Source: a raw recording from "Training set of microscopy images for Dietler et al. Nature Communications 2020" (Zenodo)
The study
The authors gathered phase-contrast images of live budding yeast (Saccharomyces cerevisiae, W303 background) to train YeaZ, a neural network that segments yeast cells. The whole collection includes normally growing, cell-cycle-arrested mutant and DNA-damaged cells, in synthetic complete medium with glucose, galactose or raffinose.

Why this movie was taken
It is one of many training recordings, not a designed test, and has no designated control. It appears to be one crop of a larger field; other crops with the same source name are inferred to come from that field. Genotype, sugar, treatment and any stimulus times are unknown. Per the general methods, cells were in a CellASIC microfluidic chip, imaged at 60x with an Orca-Flash4.0 camera. There is one greyscale phase-contrast channel and no fluorescent marker; bright rims are phase halos. The crop is 256 x 256 pixels at about 0.108 µm per pixel (inferred), about 28 µm across. There are 5 frames, inferred to be in time order; frame interval, its evenness and real times are unknown. Contrast scaling is fixed (gamma 0.8), without registration, so whole-field shifts may be stage drift.
Question the movie can be asked: what, if anything, changes in the number, size, shape, position or internal appearance of the cells across the five frames?

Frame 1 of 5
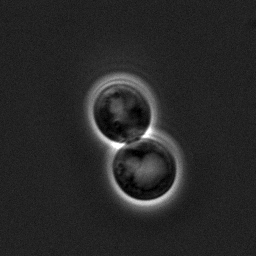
Two rounded budding yeast cells, joined at one narrow contact, make up this system. A yeast cell grows by steering secretory vesicles along actin cables to a bud. It then passes a nucleus through the septin-ringed neck, closes the neck with an actomyosin ring and chitin-rich septum, and finally digests the septum so that mother and daughter part. Turgor presses outward on the stiff glucan wall, which keeps the cells round.

Phase contrast reports differences in optical density. The protein-rich cytoplasm looks dense, while the watery vacuole looks paler. The lower cell holds a large, two-lobed vacuole that pushes cytoplasm toward its edge, where small granules, possibly lipid droplets, sit; the upper cell's vacuole is smaller and less regular. Nuclei cannot be identified with confidence.

The cells measure roughly 6 and 7 µm across, large for haploid W303, and neither carries a visible new bud. The dense, narrow junction fits a mother and nearly full-sized daughter, either before cytokinesis or divided but not yet separated. A cell-cycle or DNA-damage arrest can produce such large pairs, but ploidy and treatment are unknown. The following frames can test whether the pair separates, buds, keeps swelling or remodels its vacuoles.

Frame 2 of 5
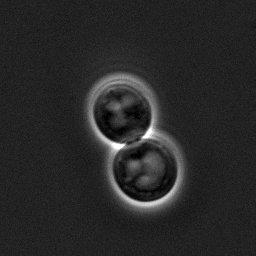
Both cells are rearranging their vacuoles while their walls and shared junction stay almost unchanged. In the lower cell, dense cytoplasm now cuts into the large vacuole from the side, leaving a broad curved compartment with a distinct lower lobe and a smaller lobe beside it. The granules at that edge are no longer visible in the same place. In the upper cell, the pale vacuolar region has become several patches.

Yeast vacuoles are known to be fluid: Vps1 and the lipid PI(3,5)P2 promote fission, while Ypt7, HOPS and SNAREs drive fusion. These lobes could be separating vacuoles or one folded vacuole turning within the cell, and a small focus change could also alter which lobes appear. Without a membrane marker, fission is unproven.

The pair neither separates nor shows a new bud. The lower cell's outline may be slightly larger, but by only about 0.1 µm, too little to establish growth. Organelle movement shows an active interior, but does not distinguish a slow cycle from arrest.

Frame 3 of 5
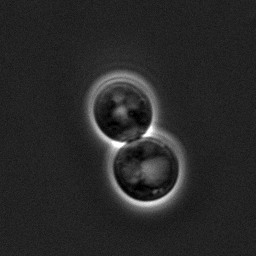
The lower cell has rounded its large vacuole into a more compact body: the curved compartment and its lower lobe are now one broad, pale mass, and the cytoplasm that cut into it has withdrawn. Lobes that fuse, or a fold that relaxes, would both give this shape, since membrane tension favours a rounder vacuole when little holds it folded. The neighbouring smaller lobe is fainter and more spread out, perhaps because it moved out of the focal plane. Small refractile granules now sit near the cell edge farthest from the junction, probably carried there as the vacuole moved.

The upper cell still has a patchy vacuolar region, but its clearest compartment is now near the cell centre. Changes in opposite directions, lobed then rounder, suggest reversible remodelling rather than steady fragmentation.

Both outlines may be wider by about 0.1 µm, hinting at growth if the trend continues, at a rate that cannot be set without a frame interval. The junction persists and no bud has appeared, so cell-cycle progress remains undetected.

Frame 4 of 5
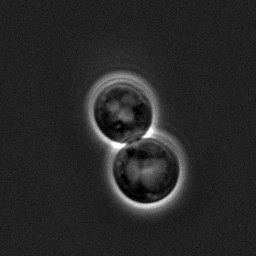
The lower cell is probably still enlarging all round. Its outline is wider again by about 0.1 µm and extends slightly farther from the junction, so the same small increase now recurs over successive frames. That makes real growth more likely than measurement noise, although focus can also shift a phase edge. Wall expansion spread over the whole surface, with no bud, would fit either G1 growth or an arrest in which growth continues, as in yeast blocked from starting a bud (PMC6303054); the upper cell barely changes in size.

The lower cell's vacuole is lobed again: its smaller lobe is clearer and presses against the broad one, with only a narrow cytoplasmic cleft between them. The rounding seen earlier was therefore temporary, or partly a change of view, and need not have involved fusion. In the upper cell, two pale compartments now lie side by side near the centre, and a small granule, possibly a lipid droplet, appears in dense cytoplasm toward the junction. The pair remains attached.

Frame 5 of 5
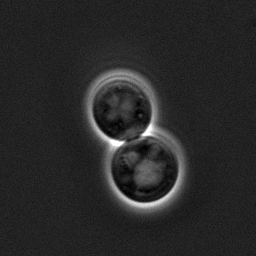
The lower cell's two vacuolar lobes have moved apart: the smaller now sits nearer the junction, separated by a clear band of cytoplasm, about 0.5 µm across, from a rounder, broad vacuole. They could be separate vacuoles moving past each other, or lobes still connected outside the focal plane, so fission remains unproven. Small granules line the cell edge beside the smaller lobe.

In the upper cell, the two clear compartments have given way to several fainter patches with thin strips of cytoplasm between them. A ringed granule, possibly a lipid droplet, lies near the side wall; it could be the earlier one displaced or another coming into focus.

The lower outline is again wider by roughly 0.1 µm, supporting unpolarised growth, though focus could contribute. Both cells stay round and joined, without a new bud. Across the movie, vacuoles reorganise repeatedly while cell number stays at two. Over the same five frames, most cells in companion recordings that probably come from this field put out buds, so conditions there allowed budding; this pair had not visibly started one. A longer G1 or an arrest limited to these cells both remain possible.

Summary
Two large, rounded budding yeast cells stay joined at one narrow junction from frame 1 to frame 5. In yeast, turgor stretches the wall while secretion supplies new membrane and wall-building enzymes. Polarised secretion makes a bud, whereas dispersed secretion enlarges the whole cell. The lower cell appears to do the latter, widening from about 6.7 to 7.1 µm in small steps. The upper cell gains only about 0.2 µm, close to the measurement limit. Without a frame interval the growth rate is unknown.

The vacuoles rearrange between every pair of frames. The lower cell's vacuole is two-lobed in frame 1, indented by cytoplasm in frame 2, more compact in frame 3 and lobed again in frame 4; in frame 5 its lobes stand apart. The upper cell's smaller compartments also shift, and they look fainter in frame 5. These changes fit vacuole movement, folding or fusion and fission, which a single focal plane cannot separate. Neither separation nor a new bud appears.

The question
The movie answers this partly. Cell number stays at two in all five frames, both cells remain round, and their relative position and dense junction persist. The pair's slight shift in frame 5 is probably stage drift, since the other crops with the same source name shift the same way. The lower cell probably enlarges, most clearly when frame 1 is compared with frame 5, although focus could contribute; growth of the upper cell is uncertain. Internal appearance changes clearly: the lower vacuole's shape differs in every frame, and so do the upper cell's compartments.

Those other crops, probably from the same field, are not designed controls but give a comparison. Most of their cells are unbudded in frame 1 and carry buds by frame 5. Conditions there allowed budding, and one bud just emerging in frame 1 reached roughly 3 by 4 µm while still attached. The budded phase of engineered giant yeast averages 95 min (PMC6303054), so the recording probably spans tens of minutes. The pair may be in a longer G1 or arrested; the movie cannot show which, because interval, genotype and treatment are unknown.

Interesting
1. The lower cell seems to enlarge more than its partner. If both are near-spherical, its volume rises by roughly 20%, against perhaps 10% for the upper cell. An unbudded cell in a companion crop varied by only about 0.15 µm and returned to its starting width, so the lower cell's 0.4 µm exceeds that variation but the upper cell's gain barely does. The partners may differ in growth or cell-cycle state. Confidence is moderate for lower-cell growth and low for the difference. Timed z-stacks with a wall stain and a Whi5 reporter could test this.

2. The lower vacuole becomes compact, then lobed again, without progressive fragmentation. This suggests reversible remodelling, perhaps with fusion and fission in balance. Confidence is high that its appearance changes and low about the mechanism. Vph1-GFP z-stacks, with *vps1* or *ypt7* mutants, could distinguish folding from fission and fusion.

3. The dense junction persists while the lower cell probably grows, and neither cell buds. Similar dark contacts persist in the companion crops between cells that have already started new buds, so the junction need not mean that division is unfinished; an undigested septum, or simple adhesion, is the likelier reading. Confidence is high for persistence and low for the cause. Myo1 and nuclear markers, a membrane-bound dye and calcofluor would reveal whether the cytoplasms are separate; a mild wall-digestion test could then show whether only wall holds them together.

